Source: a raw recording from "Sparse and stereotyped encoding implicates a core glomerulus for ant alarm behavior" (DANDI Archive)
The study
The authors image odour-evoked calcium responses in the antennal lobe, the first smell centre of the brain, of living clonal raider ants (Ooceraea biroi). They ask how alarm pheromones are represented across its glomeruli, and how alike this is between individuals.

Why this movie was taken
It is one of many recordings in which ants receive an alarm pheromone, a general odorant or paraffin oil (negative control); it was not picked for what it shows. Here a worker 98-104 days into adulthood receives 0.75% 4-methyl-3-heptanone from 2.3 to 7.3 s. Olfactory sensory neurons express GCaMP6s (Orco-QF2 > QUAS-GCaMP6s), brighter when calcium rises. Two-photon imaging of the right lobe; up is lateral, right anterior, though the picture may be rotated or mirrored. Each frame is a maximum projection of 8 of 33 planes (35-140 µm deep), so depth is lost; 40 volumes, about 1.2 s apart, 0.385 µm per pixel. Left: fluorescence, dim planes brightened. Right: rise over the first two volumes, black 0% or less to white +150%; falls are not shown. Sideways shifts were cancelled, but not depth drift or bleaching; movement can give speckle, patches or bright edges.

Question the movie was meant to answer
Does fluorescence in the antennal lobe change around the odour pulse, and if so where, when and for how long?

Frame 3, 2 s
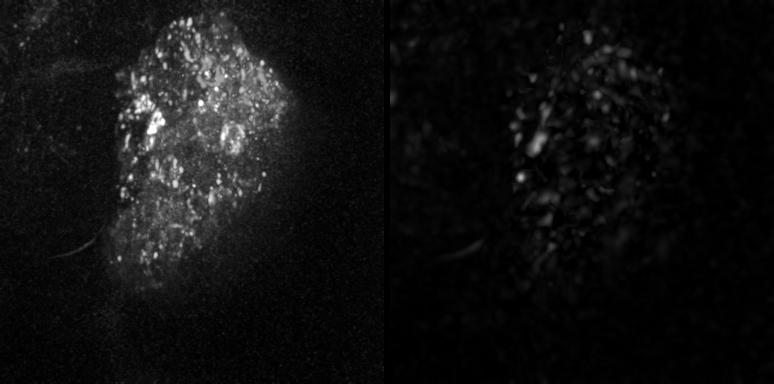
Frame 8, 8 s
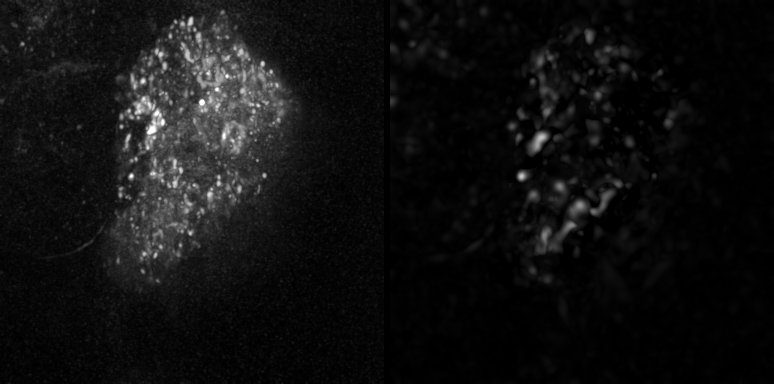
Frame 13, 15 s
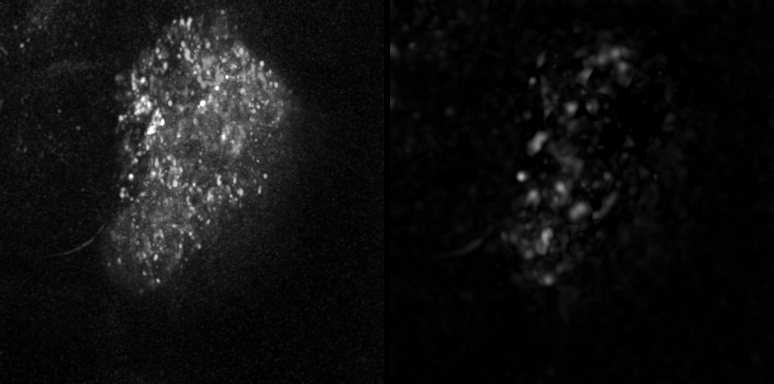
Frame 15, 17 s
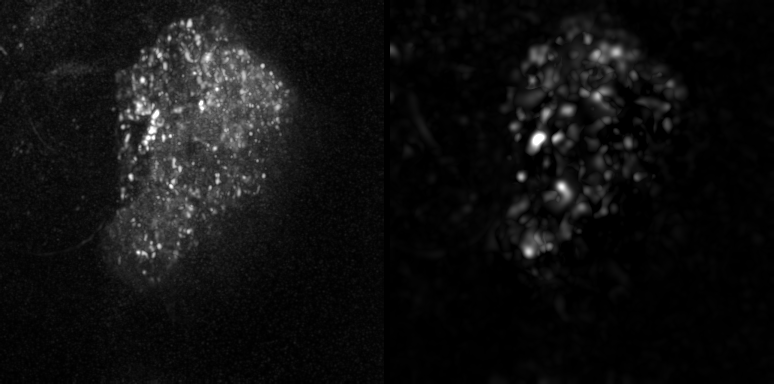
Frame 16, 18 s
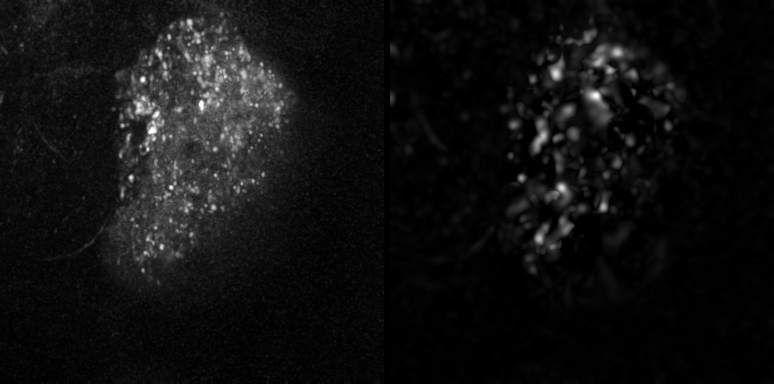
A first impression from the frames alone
One small sensory patch fills during the 4-methyl-3-heptanone pulse and fades over about 10 s. Frames: the patch is filled by 5 s and keeps its tapering outline while nearby specks change. It holds through 8-10 s, dips at 11 s and fades unevenly to about 15 s. Notes: it repeats in this ant with the same odour, more strongly, and is almost absent with 4-methyl-3-hexanol. Established: Orco neurons sharing a receptor converge on a glomerulus, and few glomeruli respond to alarm pheromone in this species. Inference: one weakly driven glomerulus at 0.75%. The rise is small (20-25%) beside the concurrent depth drift, so this trial alone would not prove it.

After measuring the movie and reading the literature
Faint single-spot response to an ant alarm odour
In one ant's smell centre, a spot about the size of one glomerulus brightens modestly during a weak puff of alarm pheromone and fades within about ten seconds, and does so again in the only other trial of that odour we had for this ant, but no solvent-only control was available.

Not tested: no paraffin oil movie was available and the full stack could not be followed in depth. The claim is therefore limited to one ant: a glomerulus-sized patch brightens during the 4-methyl-3-heptanone pulse in 2 of 2 trials.

Sensory neurons with the same receptor send their axons to one glomerulus, so a weak odour response should fill a compact spot after odour arrival and recur in the same place. The patch, about 12 um across at the posterior-lateral edge, does this. Its core rises from 6% at frame 4 to 25% at frame 8, dips at frame 10 and falls to 10% at frame 14; in the replicate it steps from 3 to 30% at frame 5 and peaks at 51%. Chosen from the replicate alone, the site stands in the top 0.13% of the lobe in this movie. Raw fluorescence rises 11% while comparable tissue loses 4%.

The projection could have helped to make it. A maximum over eight planes turns depth movement into apparent rises, and the lobe jumps at frame 3. The outer part of the patch already shows 16% then, so part of the rise is probably movement. Two points favour calcium for the core: it fills after the jump, in the window with the least change in lobe appearance, and the patch scores nothing in 22 later windows with more drift. Averaging over frames did not create it, since it is visible frame by frame. The baseline is only two volumes.

Several measurements go against a strong claim. Three other spots outrank the patch in this movie. Mean brightness does not distinguish it from the hexanol trial (7.9 against 7.8 points). Joint scores as high as the patch's arise elsewhere in 5 of 22 later windows, and 11.2 arises for a mismatched odour pair. Spatial offsets equal it in 3 of 332 cases. In hexanol, 1 trial, the core stays at 10% or less, but a spot 7 um away at the patch's edge reaches 67-88%. Odour preference is thus tentative.

Other ants do not establish generality: 0 of 2 show a secure homolog with this odour. 'Only one patch' is also unproven, since a medial site may respond.

The source paper could not be read. The nearest paper opened, PMC11265976, already reports that this odour drives few glomeruli in this species. What remains new is a faint low-dose example of unidentified position. That the odour itself, a single glomerulus or a particular receptor is responsible is inference.

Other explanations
1. Depth drift (about 12%). For: movement step at frame 3; maps outside the patch also correlate between the heptanone trials (r 0.42; far windows median 0.40, max 0.87; patch window 0.63); drift windows can give high joint scores elsewhere. Against: the core rises after the step, at the window of least change, and the patch does not score in any later drift window; most of the rise survives drift regression (20th percentile +4.7 to +9.6, SD 3.0, frames 5-9).

2. Air, valve or solvent response (about 7%). For: no paraffin oil movie. Against: same valve schedule with hexanol does not fill the core (1 trial).

3. Spontaneous activity (about 1%). Against: same place and onset frame in 2 of 2 trials.

4. More than one responding site. A medial site near (184,170) rises from 9 to 86% in the replicate but fluctuates and does not recover; near there a shared score of 5.7 also appears, as does 6.0 at (206,187). Undecided, so 'only one' is not claimed.

5. The hexanol spot at (78,169) is part of the same glomerulus. It stays high to frame 22 and the same spot rises with late drift in both heptanone trials, which suits a moving bright structure, but this is not excluded.

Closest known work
Nearest, opened: PMC11265976. Same species, sensor and method; 4-methyl-3-heptanone drives few glomeruli (median 2 responding ROIs in old ants at 48%); focal glomeruli PG_b, PG_a, G1-G4, of which PG_a does not respond to this odour. Differs: 3% and 48% doses, ants of about two weeks and two months (compared with 90-day data), paraffin oil check before each experiment, single glomeruli followed in chosen planes. Left as new: only a low-dose (0.75%) example at one position in one ant, whose identity cannot be matched from text.

PMC9941220 (passages opened): alarm pheromone and behaviour; no lobe imaging in those passages.
PMC13733831 (short entry opened): spontaneous sensory neuron activity in pupae; different stage.
PMC2841603 (not opened): carpenter ant lobe, general odorants.

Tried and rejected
- ROI mean dF/F: does not separate heptanone from hexanol (onset difference 7.9 against 7.8); kept only as a weakness.
- Map similarity as proof of a repeat: far windows reach r 0.87.
- Joint-site search as decisive by itself: odour-mismatched pairs give pulse scores of 11.2 at (242,155) and 9.1 at (79,165), close to 11.5, and 5 of 22 later windows exceed it. Retained only with the offset null and the held-out test.
- Earlier wording 'hexanol does nothing at the site': narrowed to the core, because of the spot at (78,169).
- Homologs: rec_15997809 has two puncta near (100,158), 6% at frame 5, about 60% at frame 7, about 40% at frame 25; slower and only roughly comparable. rec_15993618 is too disturbed by movement. rec_15994113 has a brief hexanol patch at (171,137), elsewhere in the lobe.

